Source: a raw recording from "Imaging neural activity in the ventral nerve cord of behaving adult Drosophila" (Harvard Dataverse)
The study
The authors open the dorsal thorax of adult flies so that the nerve cord and neck connective can be imaged by two-photon microscopy while the legs move freely on a spherical treadmill.

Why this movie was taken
It is one whole trial of many, collected to find out what Moonwalker Ascending Neurons (nerve cord to brain) encode; earlier work had only activated them artificially. Left: x-z cross-section of the neck connective in a MAN > GCaMP6s; tdTomato female. Cyan is GCaMP6s (calcium), red is tdTomato (activity-independent), white is both; cyan rising relative to red reports calcium, while shared shifts or changes suggest tissue motion. The line labels a dorsal and a ventral pair, but spots are not individually identified and the fly's left and right are unrecorded. Width is 0.104 µm per pixel; depth scale is unknown. Each frame averages 2 scans, with no motion correction added. Right: simultaneous infrared side view, one snapshot per frame, so steps and walking direction are not resolved; yellow is a computed tint for movement. 300 frames, 0.727 s apart, 0-217.3 s. Air puffs at 189.6, 191.7, 193.3, 194.9, 197.4 and 198.6 s; no control group.

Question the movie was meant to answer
Does calcium in these axons change over the trial, and how does any change relate to the fly's behaviour?

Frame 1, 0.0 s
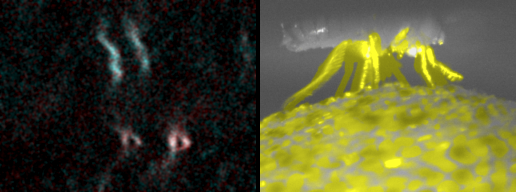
Moonwalker Ascending Neurons carry information from the leg-controlling ventral nerve cord up to the brain, and this cross-section cuts their axons in the neck connective. Artificially activating neurons in this line was already known to influence backward walking, but that does not reveal what they normally report. They might signal ongoing leg movement, a change of behavioural state or a sensory event. Spikes open voltage-gated calcium channels, and GCaMP6s brightens as it binds the calcium, with decay slow enough to outlast individual steps; tdTomato shows whether an axon has merely shifted in the imaging plane. The trial follows spontaneous behaviour, then adds air puffs near its end.

Four labelled profiles are present: two elongated ones and, well separated from them, two compact ring-like ones, probably the dorsal and ventral pairs. The elongated pair has more GCaMP6s relative to tdTomato than the ring-like pair. That could reflect differing calcium, but expression or optics could equally explain it, so this is only a starting ratio. Each ring is probably one axon caught in two positions as tissue moved between the averaged scans, not a hollow axon. Movement tint covers the legs and much of the ball, so the fly is probably moving its legs and turning the ball, in an unknown direction.

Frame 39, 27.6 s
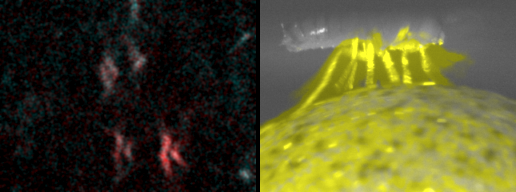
The elongated pair's calcium drains during unbroken movement and returns in two sharp steps as movement breaks off. While the legs and ball move continuously, both axons lose GCaMP6s relative to tdTomato by 4.4 s and are strongly tdTomato-dominated through 14.5 s, as expected if GCaMP6s is decaying after activity that began before the recording. Between 14.5 and 16.0 s both jump back to about their starting ratio, just as the fly pauses for a single frame, then fade by 20.4 s in renewed movement. A smaller rise at 22.5 s comes as the ball stops and legs at one end lift off, probably to groom; it is gone by 25.4 s. Spiking when movement is interrupted would explain both rises, as would a drive that also halts the fly.

The ventral-type profiles follow another course. One stays near balance or slightly GCaMP6s-rich through most of the first 21 s of movement, even while the elongated pair is low; its partner sinks from about 8 s. Once the fly stands, both become strongly tdTomato-dominated by 26.2 s. A shared optical change therefore cannot explain the elongated pair's early loss, and this ventral-type axon looks more closely tied to movement than the elongated pair does.

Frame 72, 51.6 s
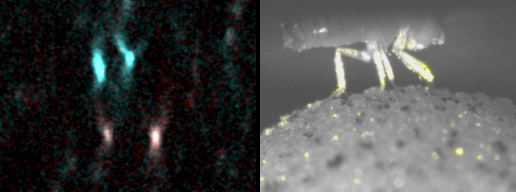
The elongated, probably dorsal pair is driven in three calcium rises, a strong, a modest and another strong one. Both axons jump from slightly tdTomato-leaning at 29.8 s to GCaMP6s-rich by 30.5 s, stay high to about 37 s and return to balance by 39.2-40.0 s. They rise modestly at 41.4-42.9 s, sink to tdTomato-dominated by 46.5 s, then gain roughly fourfold between 47.3 and 48.7 s and hold through 51.6 s. Their joint timing suggests shared input or coupling, though the frames cannot tell which.

The ventral-type axons keep their own timing. One gains slowly and is GCaMP6s-rich from about 37 to 44 s, in sustained movement, including while the elongated pair is at its 39-40 s low. Its partner flares from tdTomato-rich to balanced at 32.7-34.2 s, while legs at the other end sweep out, then fades. A field-wide optical shift therefore cannot explain the rises.

The amount of movement alone does not predict the elongated pair's calcium. Both strong rises begin as ball movement briefly slackens, at 29.8 and 48.0 s, before the fly has stopped; the pair is low during unbroken movement at 39.2 and 46.5 s. By 51.6 s the ball is nearly still, legs at one end are held off it and the signal is high. An interruption of walking, a push on the ball or a change of behavioural state could each supply the drive.

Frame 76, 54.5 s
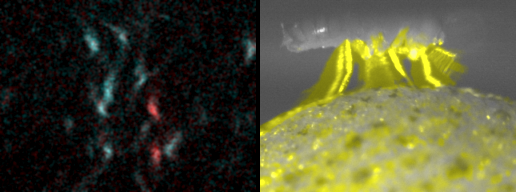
The elongated, probably dorsal axons are coming down from their latest calcium rise, and the decline begins about when vigorous movement resumes. Both stay GCaMP6s-rich through 53.1 s, slip together by 53.8 s and are still GCaMP6s-leaning at 54.5 s. Until 53.8 s the standing legs and ball are almost still and only the raised legs shift a little. The high signal may therefore be fading from earlier spiking or accompany this quiet state.

One ventral-type axon moves the opposite way. It falls to tdTomato-leaning by 53.1 s, then returns to balance or slightly above at 53.8 s and is richer at 54.5 s, when all visible legs and the ball are moving; its partner stays tdTomato-dominated. The gain appears one frame before the broad movement, but the two recordings are aligned only to about a frame, so the axon may lead the movement or simply accompany it.

By 54.5 s the connective is jolted and the four axons appear as displaced copies, not new profiles. This splitting dilutes brightness in both markers, but a ventral-type rise that the elongated pair does not share points to separate drive.

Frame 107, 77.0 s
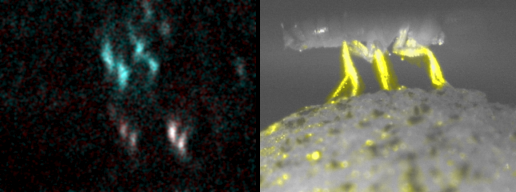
The elongated, probably dorsal axons go through two more calcium rises, each starting a few seconds into a bout of movement instead of at its beginning. Movement resumes at 54.5 s, yet their GCaMP6s keeps falling to near balance at 56.7 s, then climbs far above tdTomato by 58.1 s with no visible pause. It stays high, with small ripples, through movement and the brief stop at 65.4 s, fades from 69.1 s and is tdTomato-dominated at 72.0-74.2 s although movement is back. Between 74.2 and 75.6 s it rises about fourfold as ball movement dips and restarts, and is still high at 77.0 s with the ball nearly still. Indicator lag alone cannot account for the delay, because each rise is over within about 1.5 s. A particular action within the bout, such as a turn, backward steps or a push, or a change in behavioural state would fit; sampling is too sparse to say which.

The ventral-type axons partly follow. One sits near balance while the legs and ball move and dips around the stops at 66.2 and 69.8 s. Its partner climbs slowly from strongly tdTomato-dominated at 56 s to balanced at about 63-67 s. Both are low around 70 s; by 77.0 s the partner is near balance and the first axon has recovered.

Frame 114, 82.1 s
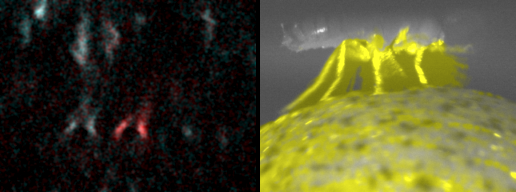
The elongated, probably dorsal axons have stopped being driven, and their calcium drains away while the fly stands still. GCaMP6s remains far above tdTomato through 78.5 s, as leg movement subsides and the ball stops, then falls stepwise from 79.9 s to near balance by 81.4 s. A decline over about 3 s fits GCaMP6s decay and calcium clearance after spiking ends. Standing still therefore does not sustain this signal, which weakens my suggestion that it accompanies quiet. Vigorous leg and ball movement resumes by 82.1 s without a rise yet, compatible with the delay seen earlier but too early to test it.

The ventral-type axons diverge: one is most GCaMP6s-rich at about 78.5-80.7 s, whereas its partner goes from near balance to tdTomato-dominated by 79.9 s and stays there. Separate inputs or unequal calcium handling could explain this. Doubled outlines at 79.9 s, with the legs still, suggest the connective can also be moved by unseen body movements.

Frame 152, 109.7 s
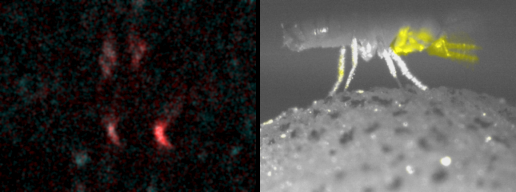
The elongated, probably dorsal axons are driven in three separate bursts, two of them at pauses, and then fall quiet. In the vigorous movement after 82.1 s their GCaMP6s sinks to tdTomato-leaning by 84.3 s. It rises at 87.2 s as the ball momentarily stops, is still raised at 90.1 s as movement ends and legs at one end lift, and drains to tdTomato-leaning by 93.0 s in the stand. Through the next movement they hover near balance and dip; at 98.9 s, when the fly briefly stands, both are clearly GCaMP6s-rich, and the strongest rise follows at 101.8 s in renewed movement. By 105.4 s, with the legs still moving, they are near balance, and at 109.7 s both are tdTomato-dominated in a lifted-leg stance. Neither steady stepping nor that posture sustains their calcium. It is renewed around interruptions and restarts, although the 101.8 s peak falls within movement.

One ventral-type axon is tdTomato-leaning in the stands at 91.6-93.0 and 109.7 s but near balance or GCaMP6s-richer at 95.9-96.7 and 101-106 s, when the legs and ball move. A link to movement fits it better than it fits the elongated pair, though its slightly low ratio at 83.6-87.2 s makes the link imperfect. Its partner stays tdTomato-dominated, perhaps from unequal expression. The paired copies during movement are the jolted connective.

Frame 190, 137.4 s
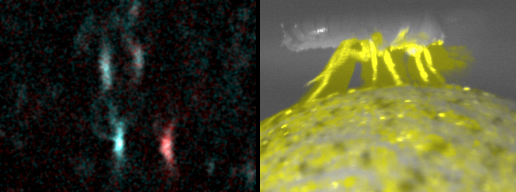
The ventral-type axons rise together and then diverge, so each has some drive of its own. All four axons are strongly tdTomato-dominated in the long stand to about 114 s. One ventral-type axon is GCaMP6s-leaning at 119.2 s while its partner is tdTomato-dominated. Both gain as movement restarts at 124-126 s, but then they separate: the partner's GCaMP6s rises to match its bright tdTomato at 126.5-127.9 s and fades somewhat by 133.0 s, while the first slips back and ends strongly tdTomato-dominated. By 137.4 s, in renewed movement, the first is strongly GCaMP6s-rich and the partner has dropped. Opposite ratio changes in neighbouring axons are hard to blame on tissue motion and suggest separate or side-biased inputs, perhaps during turning, which these snapshots cannot resolve. The partner's earlier low ratio therefore cannot be due to unequal expression alone.

The elongated, probably dorsal axons change together: low at 114.1 s, modestly raised at about 117 s after movement resumes, and drained in the stand at 120-123 s. Their low signal at 123.5 s is a leftover of that stand, since vigorous movement has only just restarted, so it says little about stepping. By 125.8 s they are strongly GCaMP6s-rich as ball movement slackens, stay high to 130.9 s, and approach balance by 133.0 s in a still fly, as indicator decay predicts.

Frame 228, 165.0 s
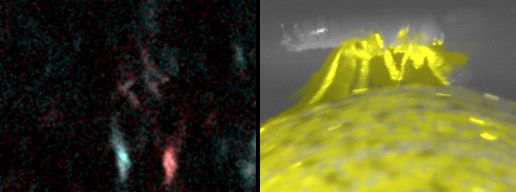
The elongated, probably dorsal axons are driven in three successive waves, each fading once the drive lapses, the last into vigorous movement. From near balance at 138.1 s they are GCaMP6s-rich by 140.3 s, during movement. They sag toward balance by 145.3-146.1 s after the ball stops, climb within about 1 s of its restarting and reach their highest ratio at 149.0 s. They sag again at 153.3-154.1 s after another stop, rise as movement restarts, and stay GCaMP6s-rich at 155.5-159.9 s. The sags take 2-3 s, like the decay seen in earlier stands, so renewed bursts of spiking fit better than one unbroken plateau. At 160.6 s, when the fly and ball are almost still, the signal is bright but already slipping; by 165.0 s, with legs and ball moving strongly, both axons are dim and slightly tdTomato-leaning. Decay after spiking stops would be enough to explain this fall of about 5 s; inhibition during walking is possible but not required.

One ventral-type axon keeps a different schedule. It falls from GCaMP6s-rich to near balance by 141.7 s, leans to tdTomato around the stands at 144-146 and 152-153 s, regains signal at 155.5 s and is clearly GCaMP6s-rich from 161.3 to 165.0 s. Its partner stays tdTomato-dominated, so there is no further alternation here. Splitting at 155.5 s is connective motion.

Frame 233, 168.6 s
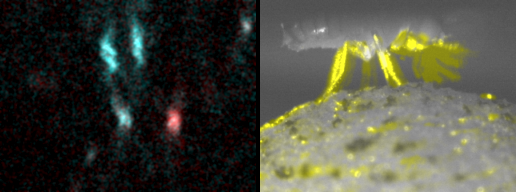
The elongated, probably dorsal axons are driven again almost as soon as their signal has drained. They remain dim and tdTomato-leaning at 165.7 s, reach near balance at 166.4 s, and are strongly GCaMP6s-rich from 167.2 s through 168.6 s. Both rise within about 1.5 s, while tdTomato does not brighten with them, so this is a calcium increase, probably from a fresh burst of spiking. A common input or coupling would explain the shared timing.

The rise comes as ball movement slackens, with one more strong frame at 167.9 s, although the legs keep shifting. It could be a delayed response to the vigorous bout or mark the transition out of it. The clearly lifted-leg posture at 168.6 s appears after calcium is already high, so it probably did not trigger this rise.

The ventral-type axons do not share the rise. One is already GCaMP6s-rich and, apart from a brief dip at 166.4 s, stays so through 168.6 s; its partner stays tdTomato-dominated. Doubled profiles at 165.7-167.9 s reflect connective motion, but a ratio change confined to the elongated pair does not.

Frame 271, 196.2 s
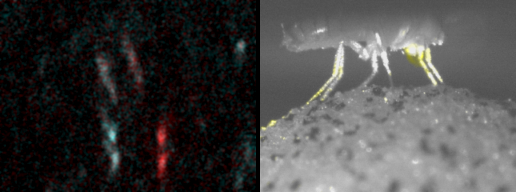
All four axons settle to their lowest calcium during a long quiet stand, then the elongated pair and one ventral-type axon are driven together once the air puffs begin. The elongated, probably dorsal pair drains to slightly tdTomato-leaning by 173.0 s, regains a little around a brief bout of movement at 173.7-174.4 s, and is tdTomato-dominated from about 178 to 189 s, as expected when spiking stops and GCaMP6s decays. The ball's markings hold their position from 178.1 to 186.8 s and only legs at one end shift, so resting posture and low calcium coincide here. Earlier high signals while standing were therefore probably residual or state-related, not a product of stillness.

The first puff, at 189.6 s, is followed by brief leg and ball movement and a small rise in the elongated pair. After the second, at 191.7 s, both become clearly GCaMP6s-rich at 192.6-194.0 s, about sixfold above rest, then sink below balance by 196.2 s despite two more puffs. One ventral-type axon rises with them, peaks at 194.0 s and is still GCaMP6s-leaning at 196.2 s, although the fly is nearly still; its partner stays tdTomato-dominated. The puff, the evoked movement or arousal could drive these rises, but not equally in every axon. The same ventral-type axon was also GCaMP6s-rich during unprovoked movement at 165.0 s, so puff sensing is not required.

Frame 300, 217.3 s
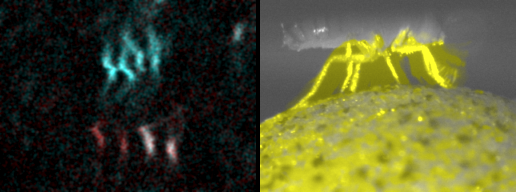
The elongated, probably dorsal axons are driven twice more, each time as movement resumes. They are tdTomato-dominated by 199.1 s, although puffs arrived at 197.4 and 198.6 s, so puffs in a nearly still fly do not obviously excite them at once. As the legs and then the ball start moving at 199.9-200.6 s they climb, and they are strongly GCaMP6s-rich at 202.0-203.5 s. The signal drains by 206.4-210.0 s while the ball is mostly still and legs at one end move, probably grooming. Movement from 210.7 s brings a modest rise, and by 215-217.3 s their GCaMP6s far exceeds tdTomato. This last rise begins about 12 s after any puff, favouring locomotor or state-related drive.

The ventral-type axons switch sides: the one active during the puffs becomes tdTomato-dominated by 210.0 s, while its partner approaches balance from 214 to 217.3 s, where each axon appears as two motion-displaced copies.

Over this trial the ventral-type axons follow movement and standing more closely than the elongated pair does. All four drain in long stands, but the elongated pair can also be low in sustained movement and is renewed in short bursts around starts, slackenings and pauses. In other flies, neurons of this line encoded pushing on the ball and backward walking more prominently than forward walking [PMC10076225]; these frames resolve neither, so that remains untested here.

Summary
Moonwalker Ascending Neurons carry nerve-cord signals to the brain. Spiking lets calcium into their axons, and GCaMP6s reports it with a lag of seconds, while tdTomato tracks tissue motion. The elongated, probably dorsal axons rose and fell together (correlation 0.97), suggesting shared input or coupling. Their calcium came in repeated bursts that rose within 1-2 s and decayed with a time constant of about 2-3 s. It drained during unbroken movement at 4.4-14.5 s, jumped back by 16.0 s as the fly paused, and was high at 30.5-37, 48.7-53.1, 58-69, 75-79, 87-90, 98.9-102, 125.8-131, in three waves at 140-160, and at 167-170 s. It reached its floor in the long stand at 178-189 s, rose sharply after the first two puffs (192.6-194.0 s), and was high again at 202-204 and 215-217 s.

The compact, probably ventral axons followed separate courses. One was near balance or GCaMP6s-rich during much of the movement and low in stands; the other was usually tdTomato-dominated but reached balance at 33, 65, 127 and 217 s. Doubled or ring-like profiles were motion-displaced copies.

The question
The movie answers partly. Calcium clearly changes, and pairs changing independently argue against motion alone. The ventral-type axons track movement: their ratios correlate with whether the ball was moving one frame earlier (0.48 and 0.42, against about 0.15 expected by chance). For the elongated pair the link is weak (0.22, chance limit 0.18). Its calcium drains in long stands, but it can also be low in sustained movement, and on average it is highest within about 1.5 s of the ball stopping. A second fly's dorsal pair likewise moved in unison and drained in stands. Puffs are confounded with the movement they evoke: in that fly one puff was followed by a dorsal rise within seconds, while two in another trial evoked movement without a prompt rise. Walking direction, including backward walking, is unresolved.

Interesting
First, the ventral-type axons diverge and sometimes swap (127.9, 137.4, 192-199 and 217.3 s). They may carry side-specific signals, such as turning or uneven leg load. I am fairly sure of the divergence, unsure of its meaning. Synchronised ball rotation and leg tracking, with each axon's side identified, would test it.

Second, the elongated pair's bursts begin around pauses, slackenings and restarts (16.0, 30.5, 48.0, 87.2, 98.9 and 125.8 s) more than in steady stepping. They may report discrete actions: other flies of this line encoded ball pushing and backward walking more prominently than forward walking [PMC10076225]. Confidence is low to moderate. Aligning calcium to ball velocity and classified pushes, then comparing flies on and off the ball, would test it.

Third, the connective shifted at 79.9 s while the legs were still, so unseen parts, perhaps the gut, abdomen or proboscis, probably moved it. Such movements could also drive calcium during apparent rest. This is speculative; filming those parts during imaging, then restraining each in turn, would test it.

